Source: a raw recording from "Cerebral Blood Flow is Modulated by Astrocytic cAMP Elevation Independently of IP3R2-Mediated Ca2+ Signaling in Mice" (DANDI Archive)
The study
Astrocytes wrap the brain's blood vessels. The authors ask whether a rise in astrocyte cAMP changes vessel diameter, and whether that needs calcium release through the IP3 receptor type 2. bPAC, a bacterial enzyme that makes cAMP under blue light, was expressed in mouse cortical astrocytes by AAV. Control mice, IP3R2 knockouts, startle and whisker stimulation serve as comparisons.

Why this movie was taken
It is one of many recordings of the cAMP indicator in bPAC and control mice, awake or anaesthetised; it was not picked for what it shows. An awake male C57BL/6j mouse (11 weeks) with bPAC gets a 1 s blue pulse at 18.9 to 19.9 s; light leaking into the camera gives an even flash. The somatosensory cortex is seen from above with a one-photon macroscope. Left: fluorescence of Pink Flamindo in astrocytes (brighter with more cAMP); vessels are dark, single cells unresolved. Right: smoothed change from the first 18 s (mid-grey none, white brighter, black dimmer; ±14.9%). Blood volume, movement and bleaching also alter brightness; motion and bleaching are uncorrected. Each frame averages four raw frames (0.8 s); the clip runs 0 to 119.2 s, an excerpt of a longer recording. Scale not recorded; the view may be rotated or mirrored.

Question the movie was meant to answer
Does the astrocyte cAMP signal change around the blue-light pulse and, if so, where, when, in which direction and for how long?

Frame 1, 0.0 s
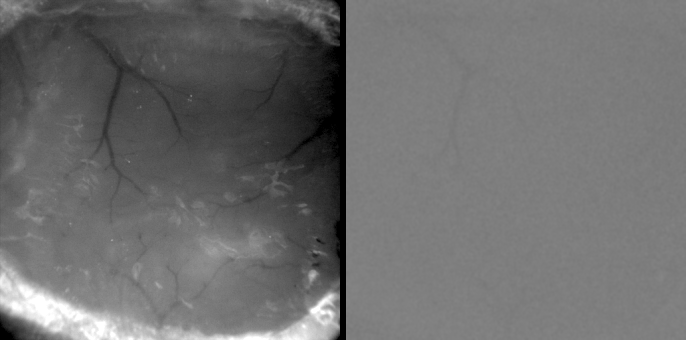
Cortical astrocytes tile this tissue and send endfeet onto nearly every vessel, placing them between neurons and blood supply. In other work, Gs-coupled receptors, such as β-adrenergic receptors, drive their adenylyl cyclases to make cAMP, which acts through PKA and Epac until phosphodiesterases break it down. Here bPAC will bypass those receptors, making cAMP from ATP directly under blue light. Pink Flamindo brightens as it binds cAMP, so the experiment asks whether a 1 s pulse raises astrocyte cAMP and how long the rise outlasts the light, as a step toward testing whether cAMP alters vessel diameter.

The astrocytes are now at rest, almost 19 s before the pulse. Their pooled fluorescence forms a diffuse sheet crossed by branching surface vessels, dark because blood absorbs light; its unevenness probably reflects expression, illumination and overlying tissue, so it cannot be read as a cAMP map. The change map is nearly uniform mid-grey, meaning cAMP sits close to its 18 s average across the cortex. Only the large branching vessel is faintly darker than its own average, which suggests slightly more blood in it, perhaps from mild dilation in this awake mouse, or a small brain movement, rather than lower astrocyte cAMP.

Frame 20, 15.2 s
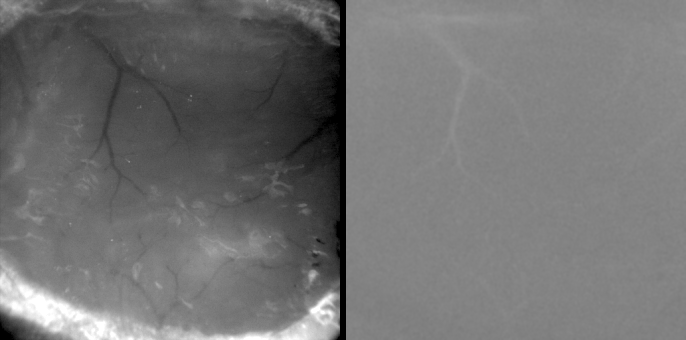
The large branching vessel is fluctuating spontaneously, and by 15.2 s it probably holds less blood than its baseline average. It stayed close to that average, at most faintly darker, through 12.8 s, then its trunk and branches turned paler together within about 2.4 s. With less absorbing blood in the path, more Pink Flamindo light escapes. A sideways brain shift would tend to give paired light and dark edges, which are not apparent, so a blood-volume change now looks more likely than movement, though a focus shift remains possible. A band near the window's edge pales too, perhaps another vessel.

The blue pulse is still almost 4 s away, so bPAC cannot be the cause. In other work, pial arteries in awake mice show slow vasomotion and arousal-linked diameter changes; brief constriction of this kind is my guess. The surrounding astrocyte sheet is only marginally brighter, which could reflect less tissue blood or a small cAMP rise; the sensor alone cannot separate them.

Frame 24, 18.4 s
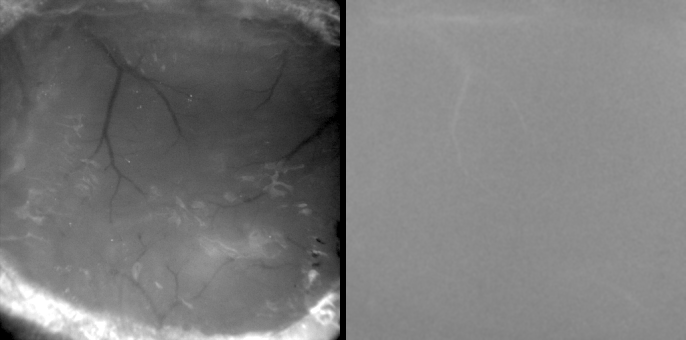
The large branching vessel held its reduced blood volume for about 2.4 s, then began to refill. Its trunk and finer daughter branches stayed paler than baseline through 17.6 s, most clearly at 16.8 s, and had lost about half of that paling by 18.4 s. The trunk's shadow became about 15% shallower without becoming wider, which fits a brief spontaneous constriction better than defocus, because defocus should broaden it. The mouse probably also moved slightly: faint paired light and dark edges appear near the window margin from 16.0 to 17.6 s and are gone by 18.4 s. The shift is tiny against the vessel's width, so it cannot by itself pale the whole tree, but arousal could link the two.

The astrocyte sheet drifts up from about 0.5% above baseline at 16.8 s to 1.7% at 18.4 s, slightly more toward the upper margin. This rise starts before the pulse and does not share the flash's spatial pattern, so leaked light is unlikely. Less blood in the tissue or movement is likelier, and a cAMP rise cannot be inferred.

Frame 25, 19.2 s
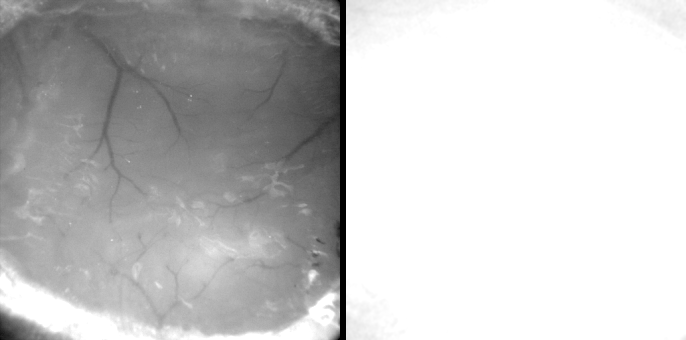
The astrocytes are now under blue light, so bPAC should be switching on throughout the illuminated cortex. In other work, its flavin-binding BLUF domain responds to a photon almost at once and activates the attached cyclase, which then makes cAMP from ATP; in neurons, currents driven by bPAC-made cAMP halve about 10 s after their peak (PMC8522238). cAMP production has therefore probably begun, but this frame cannot show it.

The whole field brightens by about a fifth within one 0.8 s step and the change map saturates almost everywhere. A control mouse shows an equally abrupt flash with the same pulse, and here the bright rim outside the exposed cortex brightens too, so leaked light makes up much of the jump and would mask any early Pink Flamindo response. The earlier brightening at 18.4 s was far smaller and differently distributed, so it was probably not part of this flash.

The branching vessel stays dark with no obvious change in calibre, though subtle changes would be missed. Brightness that remains after 19.9 s will be the first usable cAMP evidence.

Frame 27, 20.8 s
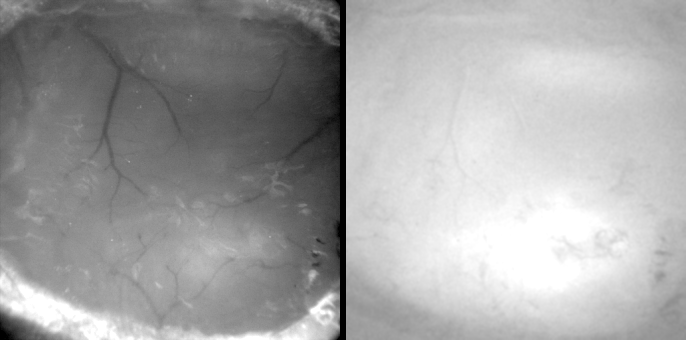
The astrocytes now probably contain more cAMP than before the pulse, since Pink Flamindo stays about 11% above baseline across the window at 20.8 s, almost a second after the light ended. In a control mouse given the same pulse, brightness had fallen to within about 1% of its pre-pulse level by this time. The rise is uneven: it reaches about 17% in one broad focus, with a weaker patch across the window, while the rim, lit strongly during the flash, is much closer to baseline. Local bPAC or sensor expression, or blue-light dose, could set this pattern.

The saturated area shrinks between 20.0 and 20.8 s mainly because the 20.0 s average still contains the pulse's tail, so this step says little about cAMP. Blue light can brighten mApple-based sensors without their ligand, but in a related calcium sensor that effect halves within a second (PMC3586699), and in cultured cells blue light alone raised Pink Flamindo little (PMC5544736). Such photoactivation could add a small part of this frame's signal.

Strand-like structures inside the focus brighten less, probably because cAMP-insensitive fluorescence there dilutes the response. The branching vessel shows only faint outlines in the map, with no clear calibre change.

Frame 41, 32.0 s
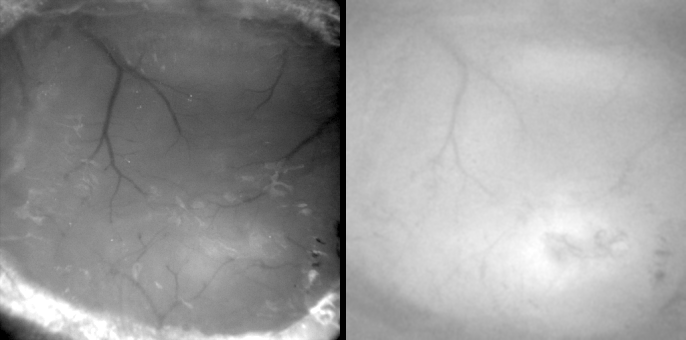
Astrocyte cAMP probably remains raised 12 s after the light, with continued production by bPAC roughly balancing breakdown. Pink Flamindo in the focus falls from about 17% to 15% above baseline by 24.8 s, changes little until 30.4 s and is only modestly dimmer at 32.0 s. Fading photoactivation could explain at most the first second, because in a control mouse nothing remained above the pre-pulse level by about 21.6 s. Most of this lasting signal therefore favours cAMP, although one control mouse is a small comparison. The focus and the weaker patch across the window keep their places, so the signal does not visibly spread.

The branching vessel is hardly visible in the map at 22.4 s, darkens with a second vessel at 24.0 to 24.8 s, and then stays dark to 32.0 s apart from a brief weakening at 30.4 s. The darkening develops while the sheet dips slightly, so refilling after the constriction seen before the pulse probably contributes. A weaker sensor response over blood would also leave a lasting dark outline; in the same mouse under anaesthesia, such outlines appear as the pulse ends and fade with the sensor signal. The vessel's optical width stays within about 2% of baseline, so dilation is not shown and cAMP cannot be credited.

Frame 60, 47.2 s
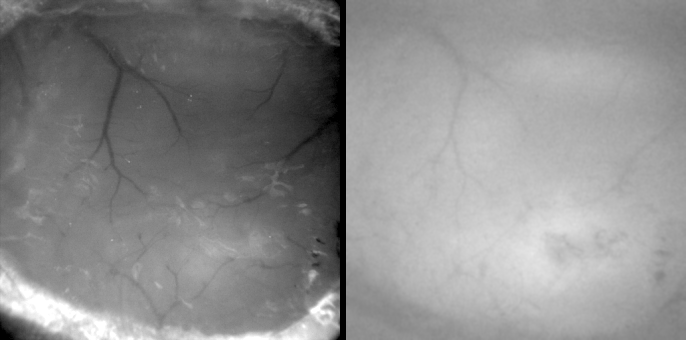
Astrocyte cAMP is probably now falling, as phosphodiesterases break it down faster than bPAC, which relaxes in the dark, can supply it. Pink Flamindo dims gradually from about 9% above baseline at 32.0 s to 6.4% at 47.2 s, ending the near-plateau, yet stays above baseline across essentially all of the cortex 27 s after the light. The focus and the weaker patch across the window fade in place, with no travelling front, which fits local production and breakdown in each region. The rim dims somewhat too, so bleaching, scattered light or blood volume probably contributes, and the decline does not give a clean cAMP clearance rate.

The branching vessel stays darker than the surrounding tissue until about 44 s, nearly vanishes from the map at 45.6 s and is clear again at 47.2 s. A weaker sensor response over blood can explain the lasting contrast, but not this loss and return within about 2 s, so small blood-volume fluctuations ride on top. No sustained calibre change is evident.

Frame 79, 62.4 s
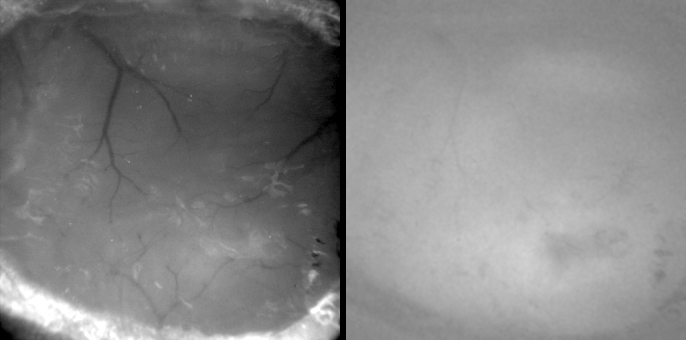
Astrocyte cAMP is probably still being cleared, with breakdown continuing to outpace what is left of bPAC's output. Pink Flamindo dims to about 5% above baseline by 60.0 s, having lost half of its early rise roughly 38 s after the light, and is little changed at 62.4 s. It remains above baseline over nearly the whole window. The focus is still brightest and fades without visible spread, while the patch across the window is now faint. This again favours local differences in production and breakdown over spread between astrocytes. Tissue near the window's upper margin approaches baseline, though bleaching could exaggerate that recovery.

One bright-at-rest patch inside the focus fades faster than the tissue around it, from about 95% of its neighbours' response just after the pulse to about 80% now. Faster local breakdown or less lasting bPAC output is possible.

The branching vessel blends into the sheet at 52.0 to 53.6 s, returns faintly dark at 54.4 to 56.8 s, fades again and shows as a thin trace at 62.4 s. Since the sheet dims only slightly over these steps, blood volume probably fluctuates on top of the weaker sensor response over blood, with a focus shift still possible.

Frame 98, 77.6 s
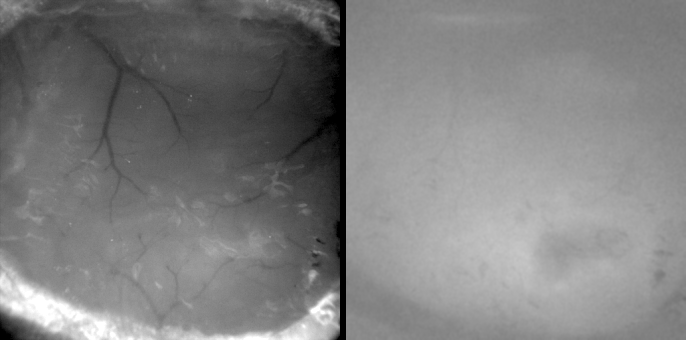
Astrocyte cAMP is probably still declining slowly, but changing blood volume now accounts for much of the short-term signal change. Pink Flamindo rises slightly across the sheet at 64.0 to 64.8 s, dips by 72.8 s, recovers at 75.2 to 76.0 s and dims again at 77.6 s. The branching vessel turns paler than its surroundings from 63.2 to 68.0 s, darkens by 70.4 s, pales again at 75.2 to 76.0 s and is faintly dark at 77.6 s. A weaker sensor response over blood cannot make the vessel brighter than the sheet, so alternating narrowing and refilling is likelier. In other work, vasomotion in awake mouse cortex covers roughly 0.05 to 0.25 Hz and comes in intermittent episodes (PMC12361817). Two pale spells about 10 s apart would fit, but do not establish a rhythm, and small movements or focus shifts could contribute.

Beneath these swings, the focus stays above baseline 58 s after the light, while the patch across the window has nearly gone and tissue near the upper margin is close to baseline. The bright-at-rest patch inside the focus now lags its neighbours most, at about 70% of their response. No sustained dilation or constriction is evident.

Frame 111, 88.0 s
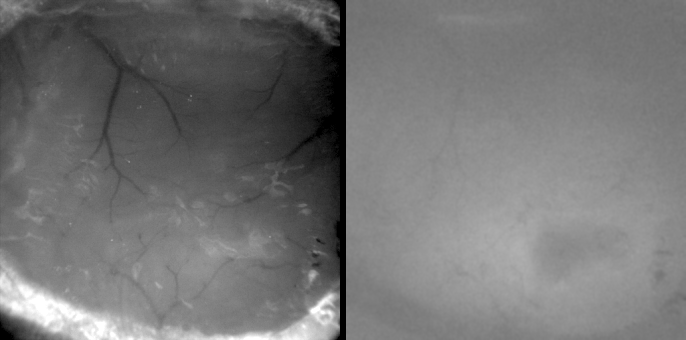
Astrocyte cAMP is probably still drifting down, as breakdown exceeds any output left from bPAC. Pink Flamindo loses more than half of its remaining signal, from 3.7% above baseline at 77.6 s to 1.5% at 88.0 s, but the focus stays above baseline in the same place 68 s after the light. The weaker patch across the window is no longer distinct, and tissue near the upper margin is at or slightly below baseline; uncorrected bleaching or added blood could make this recovery look more complete than it is.

The branching vessel is faintly dark at 79.2 s, blends into the sheet from 83.2 to 86.4 s, then darkens again at 88.0 s as surrounding tissue dims. Continuing small blood-volume swings fit this best, so the last dip need not mean faster cAMP clearance. No sustained calibre change is apparent.

The bright-at-rest patch inside the focus keeps only about 55% of its neighbours' response and extends beyond the strands, so cAMP-insensitive strands alone do not explain it. Local bleaching is unlikely to be the main cause, because the patch did not drift from its surroundings before the pulse and the gap between them has stopped widening. An earlier return of cAMP there, through less lasting bPAC output or faster breakdown, is likelier.

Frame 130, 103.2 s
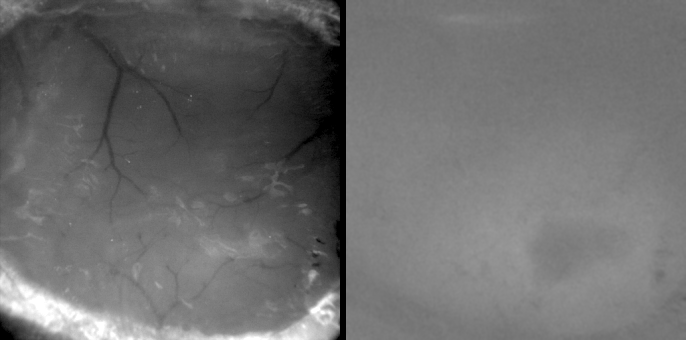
Astrocyte cAMP is probably close to its resting level over much of the window, with a small excess left in the original focus 83 s after the light. Pink Flamindo dims slowly to 100.8 s and a little faster by 103.2 s; the focus fades in place but stays slightly above baseline, while the upper margin sits at or just below it. A level below baseline more likely reflects bleaching or added blood than cAMP dropping below rest, so the true return time remains uncertain.

The branching vessel blends into the sheet from 90.4 to 96.0 s, pales along its trunk and branches at 98.4 to 100.8 s, then blends in again as the whole sheet dims at 103.2 s. Brief narrowing followed by refilling of vessels and tissue would explain both, though a focus shift could contribute. Similar paling preceded the pulse, so this looks like spontaneous vasomotion rather than a cAMP effect.

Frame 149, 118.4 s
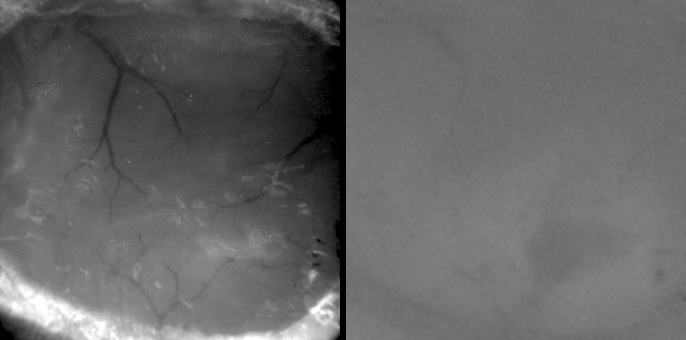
Astrocyte cAMP is probably near rest across most of the cortex, with at most a slight excess around the original focus 98 s after the light. Pink Flamindo recovers a little by 105.6 s, so the dip at 103.2 s was not lasting cAMP loss, then stays near baseline until 116.8 s. By 118.4 s it has fallen by about 1.6 points across the window and rim alike, leaving most tissue slightly below baseline. A fall this fast and even is too abrupt for bleaching or cAMP breakdown, so added blood or movement is likelier, and it does not date cAMP's full return.

The patch inside the focus also lies below baseline, but its gap from neighbouring tissue has been shrinking as those neighbours come down. That fits a patch which reached rest earlier better than one that keeps bleaching.

The branching vessel pales briefly around 105 s and 111 s, then most clearly at 113.6 to 116.0 s along with a second vessel, and both darken slightly by 118.4 s as the sheet dims. Narrowing followed by refilling of vessels and tissue fits. A pale band near the upper margin fades over the same step, so movement or focus shift may contribute. Similar paling before the pulse still argues against crediting cAMP.

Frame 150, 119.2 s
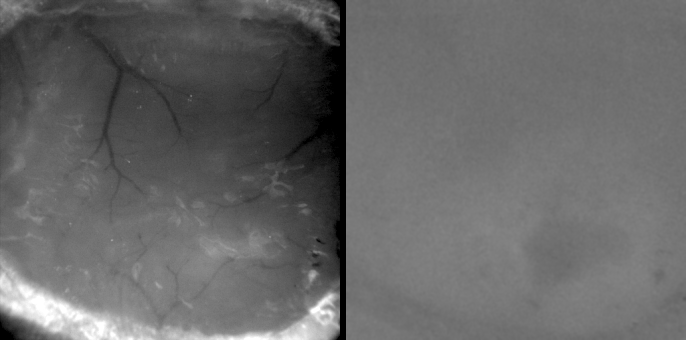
Astrocyte cAMP shows no visible change over this last 0.8 s. Pink Flamindo stays slightly below baseline across most of the window, and the patch inside the original focus remains lower still, by a little under one point. That gap is about half of what it was around 75 s, so steady local bleaching is an unlikely main cause; the patch probably returned to rest before its neighbours, with a small residual loss of sensor brightness or slightly lower cAMP not excluded.

The faint dark traces of the branching vessel and the second vessel at 118.4 s have blended into the sheet. A darkening this brief and weak could be a little added blood, a small movement or a focus shift.

Overall, astrocyte cAMP probably rose across most of the cortex after the pulse, most strongly in one focus, and declined in place over roughly 80 s or more without visible spread. Leaked light hides its onset, sensor photoactivation could inflate only about the first second after the light, and bleaching and blood blur its end. No sustained calibre change is evident.

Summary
Astrocytes make cAMP with adenylyl cyclases and phosphodiesterases break it down; here bPAC adds a light-driven source that bypasses receptors, and Pink Flamindo reports the balance. Before the pulse the astrocyte sheet was nearly flat, while the large branching vessel paled at 15.2 to 17.6 s and was only half recovered at 18.4 s, probably a brief spontaneous constriction with slight movement. Leaked light swamped the sensor at 19.2 s. By 20.8 s, after the light ended, Pink Flamindo remained about 11% above baseline across the cortex and 17% in one focus. In the focus it fell to about 15% by 24.8 s, changed little until 30.4 s, then declined slowly and in place, with half of the early rise in the sheet gone by about 58 s. bPAC output outlasting the light, then overtaken by breakdown, probably explains this course. A slight excess remained near the focus at 103.2 s; by 119.2 s most cortex was slightly below baseline after a sudden dip too fast for cAMP breakdown. Vessel brightness fluctuated throughout, without a sustained calibre change.

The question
Largely answered for this mouse. The astrocyte cAMP signal rises after the blue pulse across most of the exposed cortex, most in one focus and less in a patch across the window. The 0.0 s and 20.8 s frames show the increase, and those at 47.2 and 88.0 s show it persisting and shrinking in place. It lasts at least 40 s over most of the window and roughly 80 s around the focus. In one control mouse the same pulse left nothing above the pre-pulse level by 21.6 s, which argues against leak or sensor photoactivation as the source of the lasting rise and supports bPAC-made cAMP. Leak at 19.2 s still hides the onset, and bleaching, blood and movement blur the end at 119.2 s. More control mice are needed.

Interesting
First, a patch inside the strongest focus, bright at rest, fades faster than its neighbours. Its response drops from about 95% of theirs to 70% by 77.6 s, and the gap then halves by 119.2 s as they catch up. This is unlike steady bleaching and also appears in the same mouse's repeat awake recording. Faster cAMP breakdown or less lasting bPAC output there is my guess; I am confident of the time course, not its cause. A cAMP-insensitive sensor, recordings without blue light and histology would separate these.

Second, the focus and weaker patch fade without visible spread. This suggests astrocyte cAMP is set locally by bPAC, light dose and phosphodiesterases, with moderate confidence, because scattered light could hide short-range spread. Patterned illumination, with and without gap-junction block, would test it.

Third, the branching vessel repeatedly pales and darkens, before and long after the pulse, at irregular intervals. The pale spell before the pulse made its shadow about 15% shallower without broadening it, so spontaneous vasomotion or arousal is likelier than a focus shift. Its darker outline after the pulse lasts tens of seconds, but a weaker sensor response over blood could produce much of that. Whether raised cAMP alters vessel tone is unknown. Two-photon diameter measurements with pupil and motion tracking, over many bPAC and control trials, would show this.

